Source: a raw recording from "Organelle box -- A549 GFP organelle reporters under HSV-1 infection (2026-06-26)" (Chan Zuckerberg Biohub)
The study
A collection of live A549 human lung adenocarcinoma cells, each well carrying one GFP-tagged organelle marker, left uninfected or given mCherry-tagged herpes simplex virus 1 (HSV-1) at MOI 3, and imaged by spinning-disk confocal.

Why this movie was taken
It is one of 32 infected fields (wells B5, C5) for the marker G3BP1; 9 uninfected fields come from well A5. It was not chosen for what it shows. Top left: GFP-tagged G3BP1, a stress granule marker, as a maximum projection that may not span the cells' whole depth. Top right: label-free phase, reconstructed from brightfield. Bottom left: the virus's mCherry, which fills infected cells. Bottom right: Hoechst (DNA). The last three are single planes. There are 7 frames, at 0, 3, 6, 9, 12, 15 and 18 h after virus was added; 0.352 µm per pixel. Cells can move, divide or detach unseen between frames. Fluorescence is reduced in size and shown at gamma 0.7 with fixed contrast; the brightest parts can saturate. Bleaching, drift and focus are not corrected. Fields of one well may overlap and are not independent replicates.

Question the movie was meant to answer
Do the G3BP1 signal, the viral mCherry, the DNA stain and cell shape change over 18 h after HSV-1 is added, and if so when and in which cells?

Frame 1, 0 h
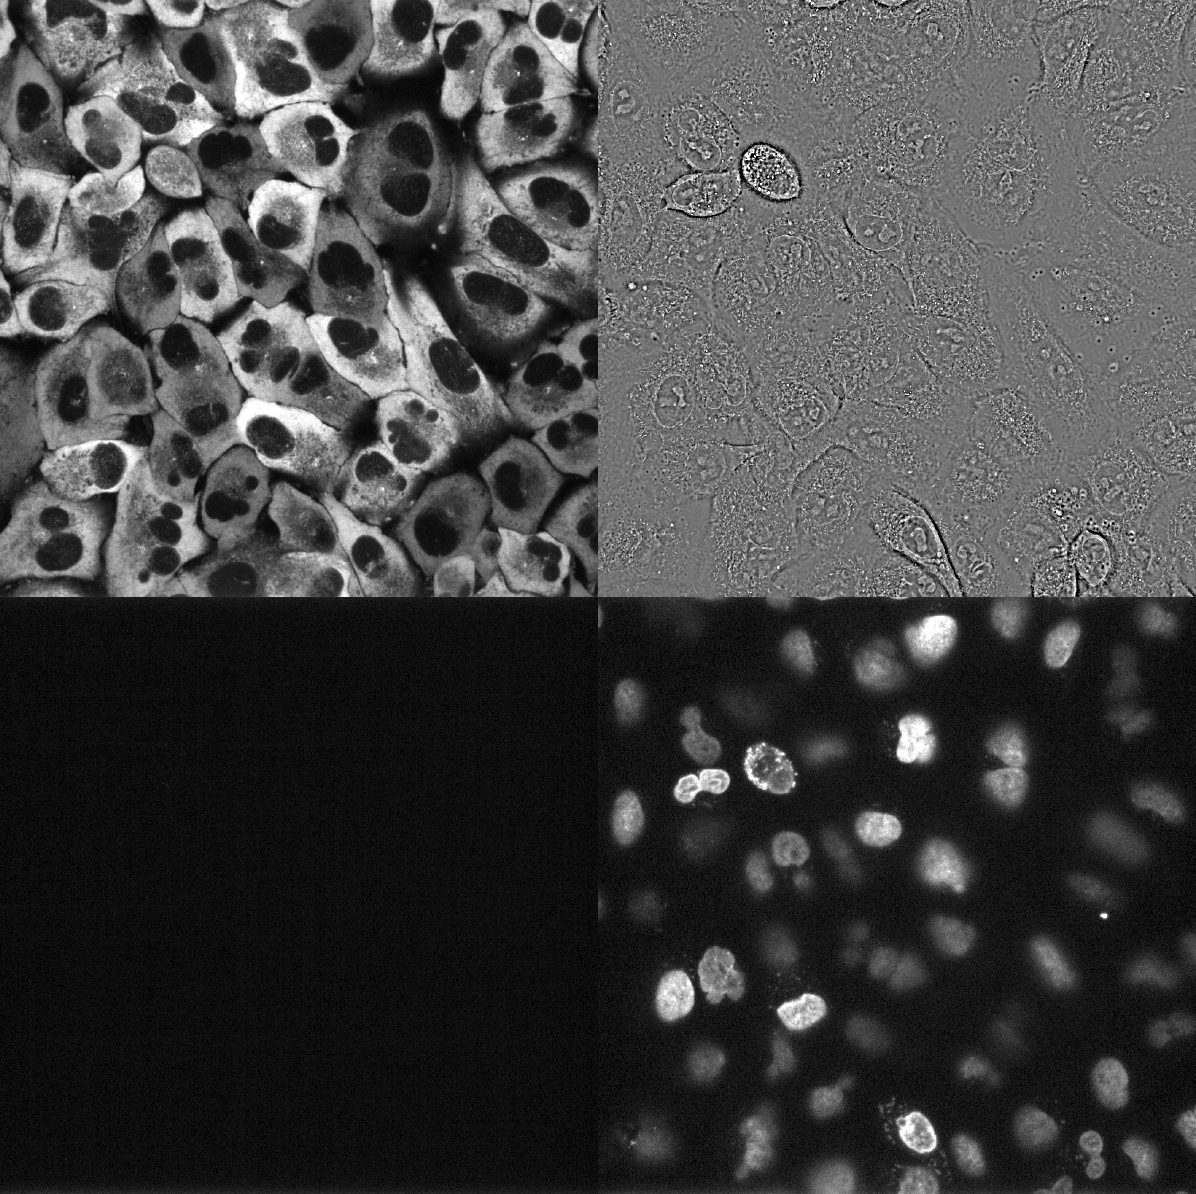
These A549 lung epithelial cells form a nearly confluent sheet, each carrying GFP-tagged G3BP1, a cytoplasmic RNA-binding protein. In unstressed cells G3BP1 is dispersed; when kinases such as PKR phosphorylate eIF2α and translation initiation stalls, it condenses with released mRNA into stress granules. HSV-1 replicates its DNA in the nucleus, and its double-stranded RNA can activate PKR. In other work, viral ICP34.5 and Us11 oppose that response and the vhs nuclease destroys mRNA, so wild-type HSV-1 need not produce granules [PMC4810271, PMC6821131]. The experiment asks which side prevails in each cell, with mCherry reporting viral gene expression.

At 0 h the cells look unstressed. G3BP1 fills the cytoplasm and leaves the nuclei dark, at levels that differ between neighbours, probably because reporter expression varies. A few small specks near some nuclei are too sparse to call a stress-granule response, and uninfected fields carry similar ones. No cell shows mCherry, as expected before viral genes are expressed. Most cells are flat and spread. Many have lobed or multiple nuclei, an abnormality that precedes infection and must not later be read as viral damage. One rounded, refractile cell carries bright Hoechst specks around its nucleus, perhaps dye held in vesicles; it is loosely attached, but nothing yet shows that it is dying. Hoechst brightness varies partly because nuclei lie at different depths from the single plane.

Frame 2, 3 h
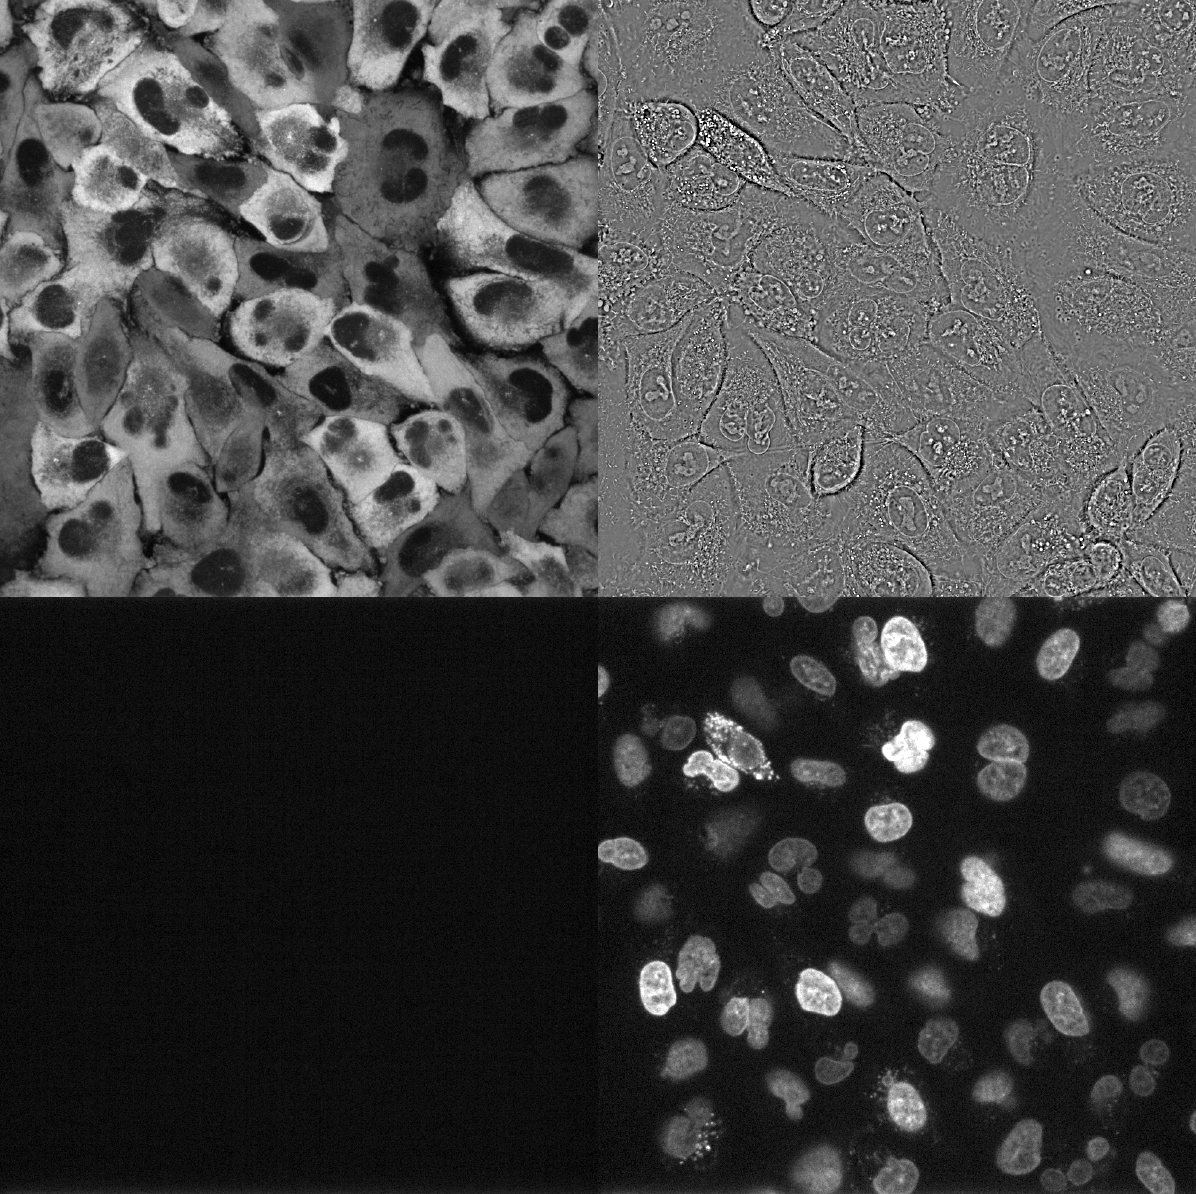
By 3 h the cells show no stress-granule response. G3BP1 is still spread through the cytoplasm, with only the sparse specks seen earlier, so there is no sign that stalled translation is driving it into granules. mCherry is also absent. Incoming genomes could already be in nuclei and transcribing immediate-early genes, but the reporter still has to be expressed, fold and mature, so its silence cannot identify uninfected cells.

The sheet itself has rearranged, yet it has not retracted: neighbours have shifted and changed shape, and G3BP1-filled cytoplasm still covers about nine-tenths of the field. The narrow dark seams and uneven margins between cells also occur in uninfected sheets, so they are better read as ordinary motility and lamellae near the substrate than as an early viral effect. Nuclei look crisper in Hoechst but none is hollow, so the change is probably focus rather than chromatin redistribution.

The rounded cell with Hoechst specks now appears elongated and attached, with the specks around a distinct nucleus, so it is probably alive.

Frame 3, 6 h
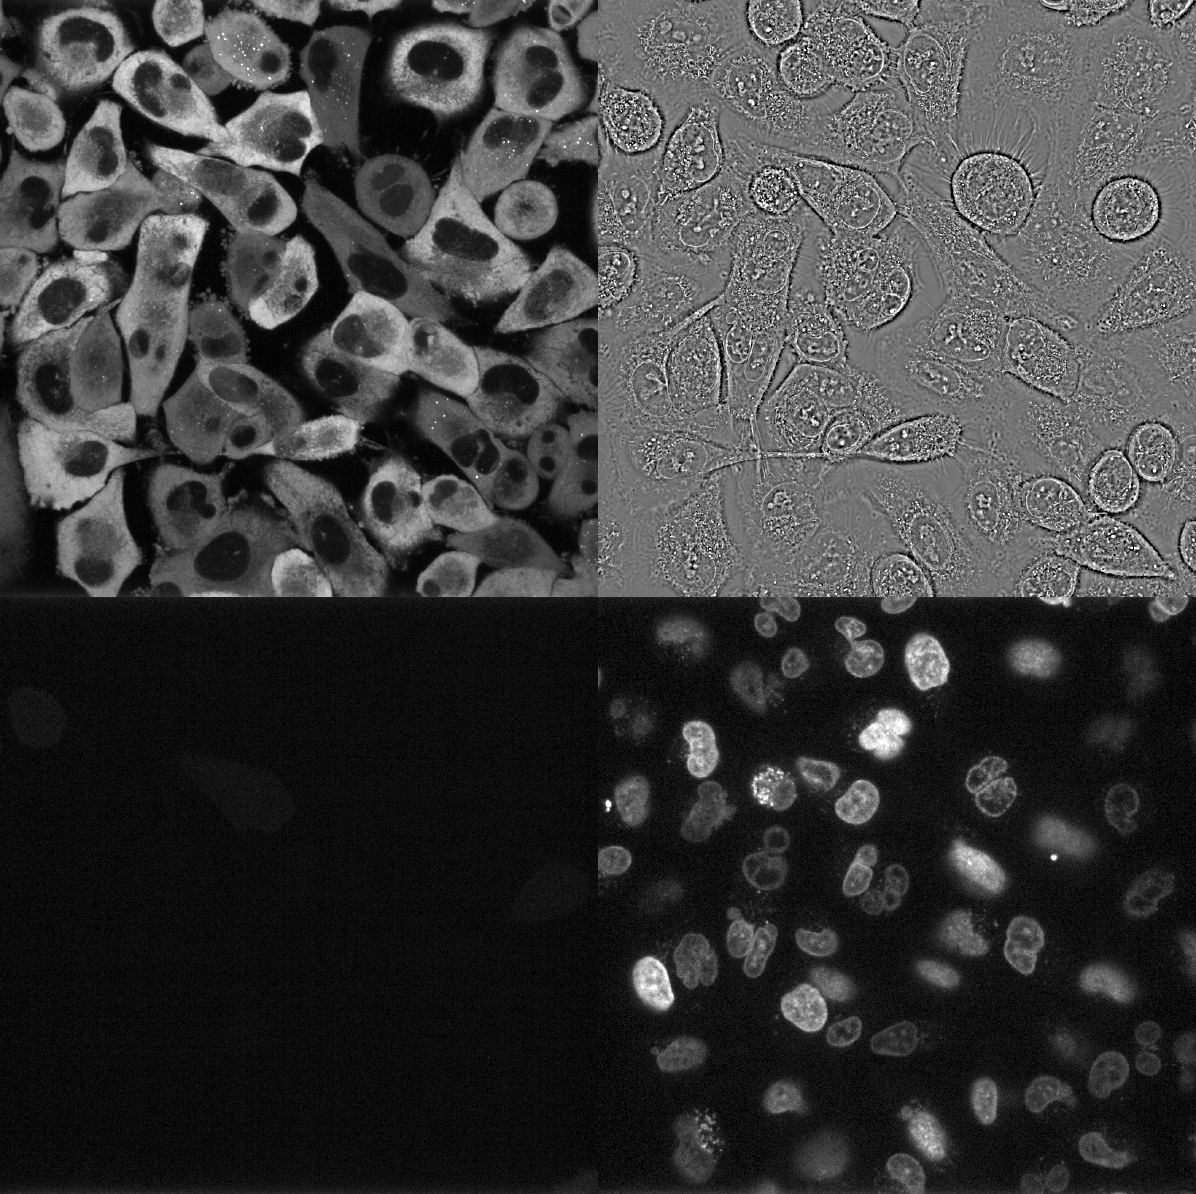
The cells are pulling in and losing contact, while the virus's reporter is only beginning to appear. Wide gaps now split the sheet, and cell cover has fallen from about nine-tenths to three-quarters of the field. Several cells have rounded up, including the large binucleate cell, which leaves thin retraction fibres where it had been spread; its intact paired nuclei argue against mitosis. HSV-1 is known to disrupt cytoskeleton and adhesion early, and uninfected fields imaged on the same schedule keep spreading at this time, so this is probably a cytopathic effect rather than imaging stress, though those fields were sparser.

mCherry is barely above background in about three cells, so viral gene expression is asynchronous or only just detectable. Those cells keep diffuse G3BP1. Small bright G3BP1 puncta instead appear in a few cells without detectable mCherry, one of them already blebbing, perhaps early or limited stress granules, or aggregates; most G3BP1 stays dispersed.

Host chromatin is starting to move in a few nuclei. DNA in the binucleate cell looks rim-like and meshed, and in one elongated, faintly mCherry-positive cell one nucleus has a paler centre while its sister is still filled. Both suggest early viral replication, though rounding changes the focal plane. The Hoechst-speckled cell appears rounded again, leaving its viability unsettled.

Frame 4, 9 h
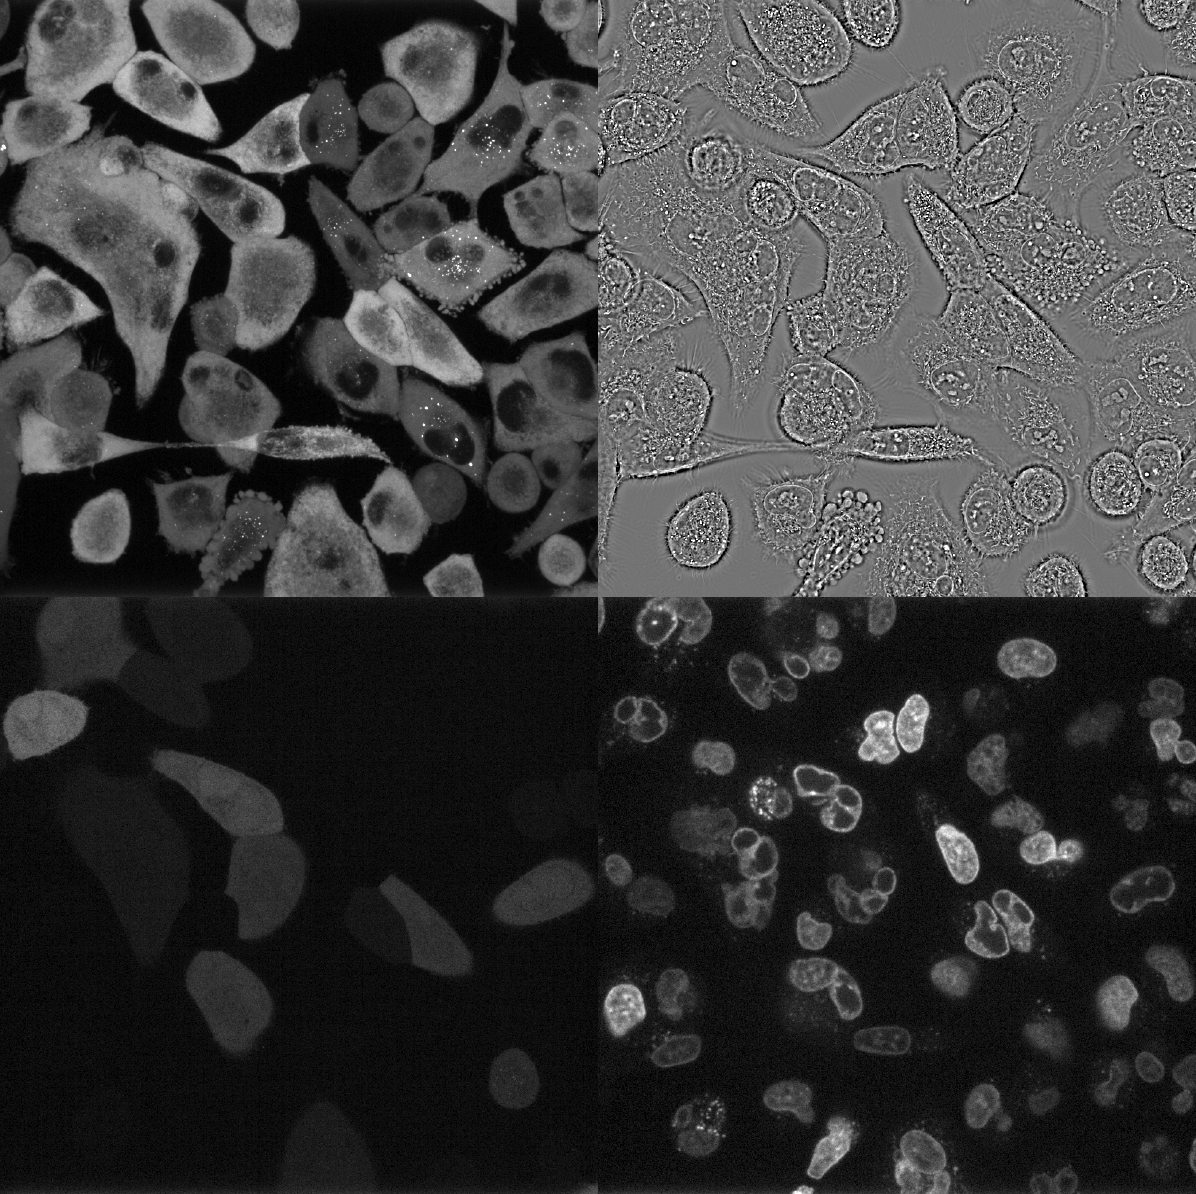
Infection has entered its productive phase in some cells. mCherry now fills about a dozen cells at very different levels, and the elongated cell that was barely positive at 6 h is clearly brighter. Both its nuclei now have stained rims around emptier centres, where at 6 h one was still filled and the other only partly cleared, and so do nuclei in several other mCherry-positive cells. About a quarter of the nuclei are hollow, against none in uninfected fields at this time. Expanding viral replication compartments are probably pushing host chromatin outward, as in other HSV-1 work [PMC5378911].

G3BP1 puncta have become more conspicuous, but mainly in cells without visible mCherry, including two blebbing cells; one of those was flat with diffuse G3BP1 three hours ago. The clearly positive cells keep G3BP1 mostly diffuse. Viral ICP34.5, Us11 and vhs may be preventing granules there, but stalled translation would also block mCherry synthesis. Uninfected fields show no such rise in puncta, so granule-bearing cells are probably infected or responding to infection around them. Nuclei look less dark for G3BP1 in many positive cells, through either rounding beneath the projection or nuclear entry.

One large, faintly mCherry-positive cell now spans ground held by several cells, with multiple nuclei, suggesting virus-driven fusion, though spreading or overlap remains possible.

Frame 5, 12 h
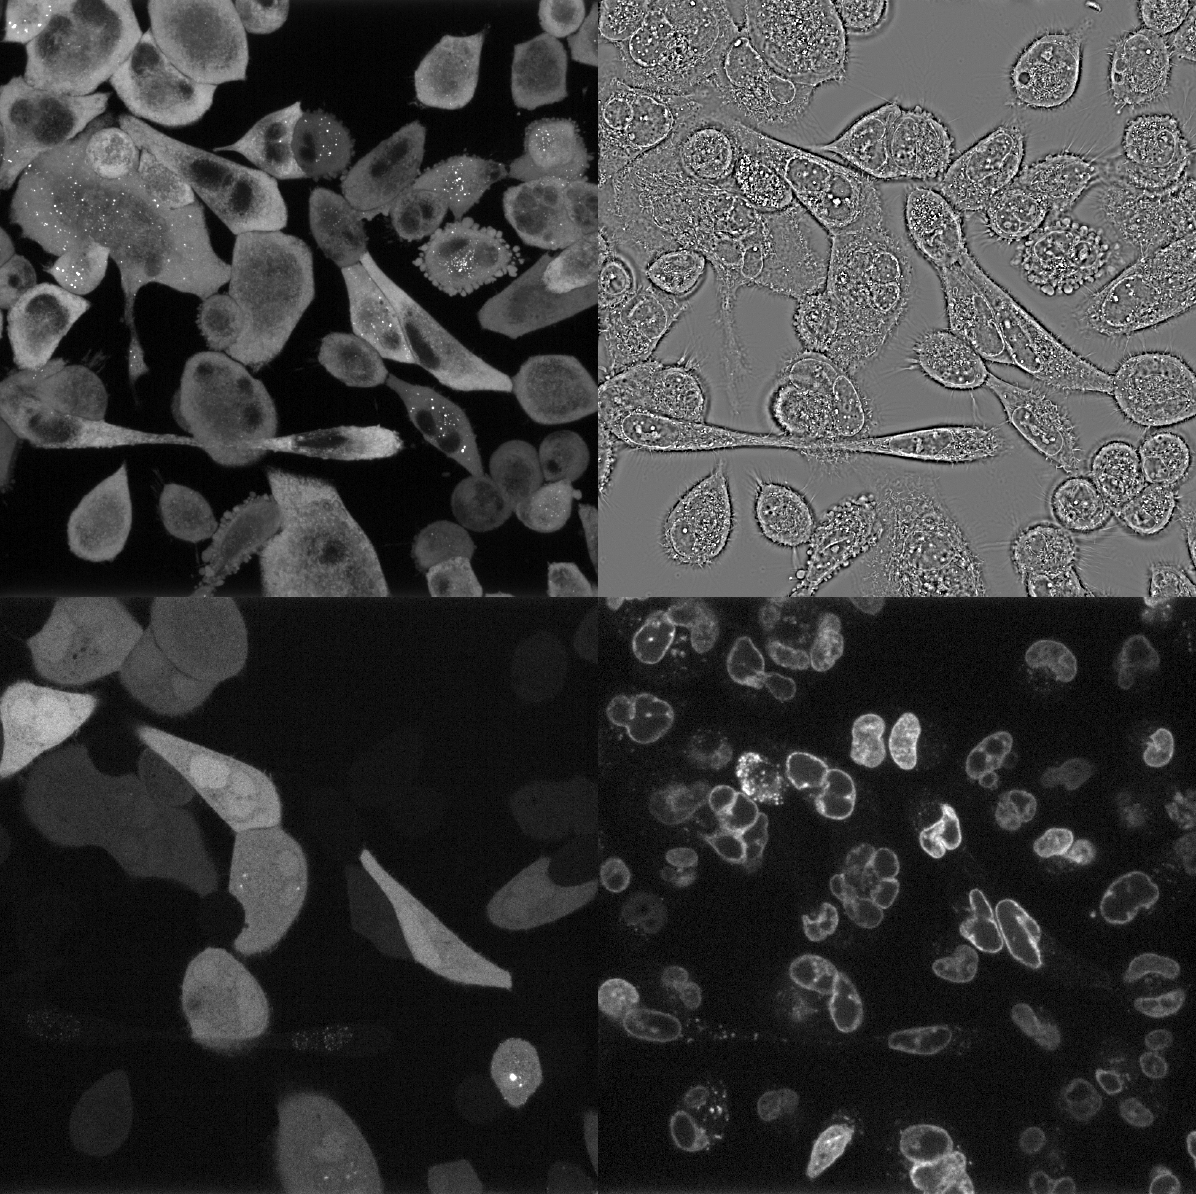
Late infection is deepening and spreading through the field. mCherry has brightened strongly in the cells already positive at 9 h and is now faint in several more, showing continued viral gene expression at staggered times. In the brightest cells mCherry is stronger over the nuclei than the cytoplasm. Rimmed, hollow nuclei are more common and sharper, now about a third of those in view, consistent with replication compartments still displacing host chromatin.

G3BP1 no longer separates by mCherry as simply as before. Puncta have roughly doubled in the large multinucleate cell and appeared in the dimmer cell of an adjoining pair, both faintly mCherry-positive, while most bright cells, including that pair's brighter partner, stay diffuse. Perhaps PKR-driven arrest limits reporter synthesis in the dim cells, or they have less viral antagonist. One blebbing cell has lost most of its puncta, so these foci are not always stable.

mCherry also gathers into bodies for the first time. Fine specks cluster in two dim, spindle-shaped cell bodies joined by a long thin process, and larger ones sit in a small round bright cell and a few others, perhaps lysosomes or aggregates.

Several bright cells now show clearly dark nuclei for G3BP1, so rounding, rather than nuclear entry, probably explains their paler look at 9 h.

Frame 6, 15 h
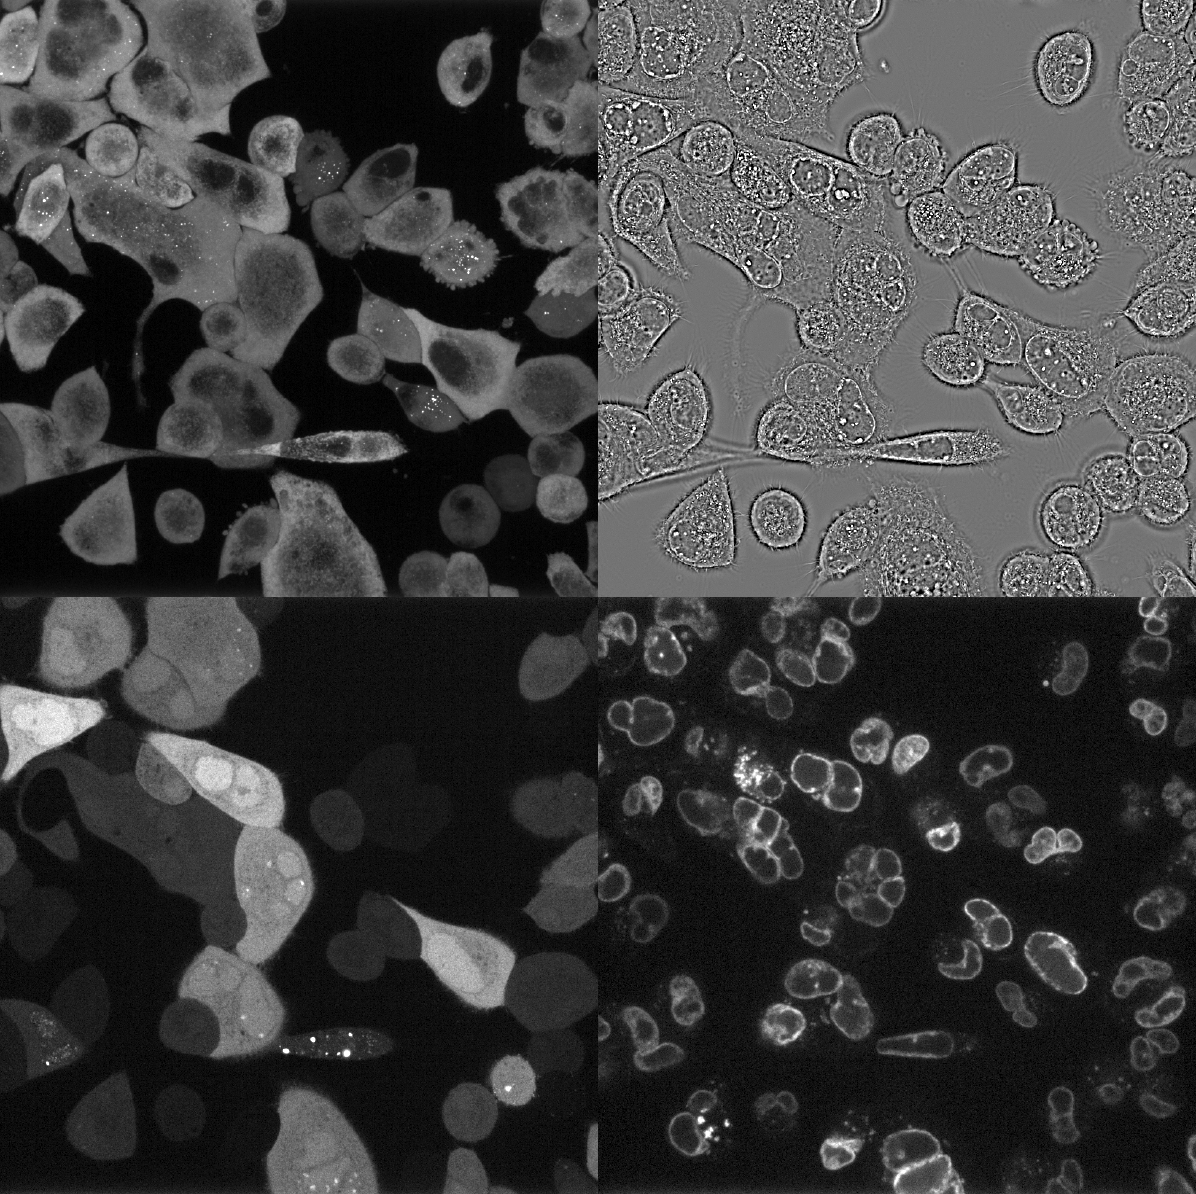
Viral gene expression has now reached most of the field. Bright cells have brightened further, with mCherry concentrated over their nuclei, and many formerly dark cells are faintly positive, either infected slowly or by a second round of virus. Hollow nuclei have risen from about a third to about three-fifths, and the nucleus in the bright cell of the adjoining pair has broadened, consistent with expanding replication compartments.

Most newly positive cells keep G3BP1 diffuse. The dim partner of that pair has lost many puncta, so its granules were partly reversible, perhaps as viral antagonists accumulated. Conspicuous puncta remain in several cells with little or no mCherry, including the blebbing one. That cell still has no detectable mCherry, yet its DNA now forms sharp rims, so it may be infected but arrested in translation, although chromatin condensing in a dying cell could look similar.

The dim, spindle-shaped cell that had fine mCherry specks now has coarse bodies. Its G3BP1 stays uneven but is no brighter at the bodies than around them, so lysosomes or aggregates fit better than stress granules, and several brighter cells hold similar bodies. The multinucleate cell keeps sharp mCherry boundaries with brighter neighbours, arguing against recent fusion with them.

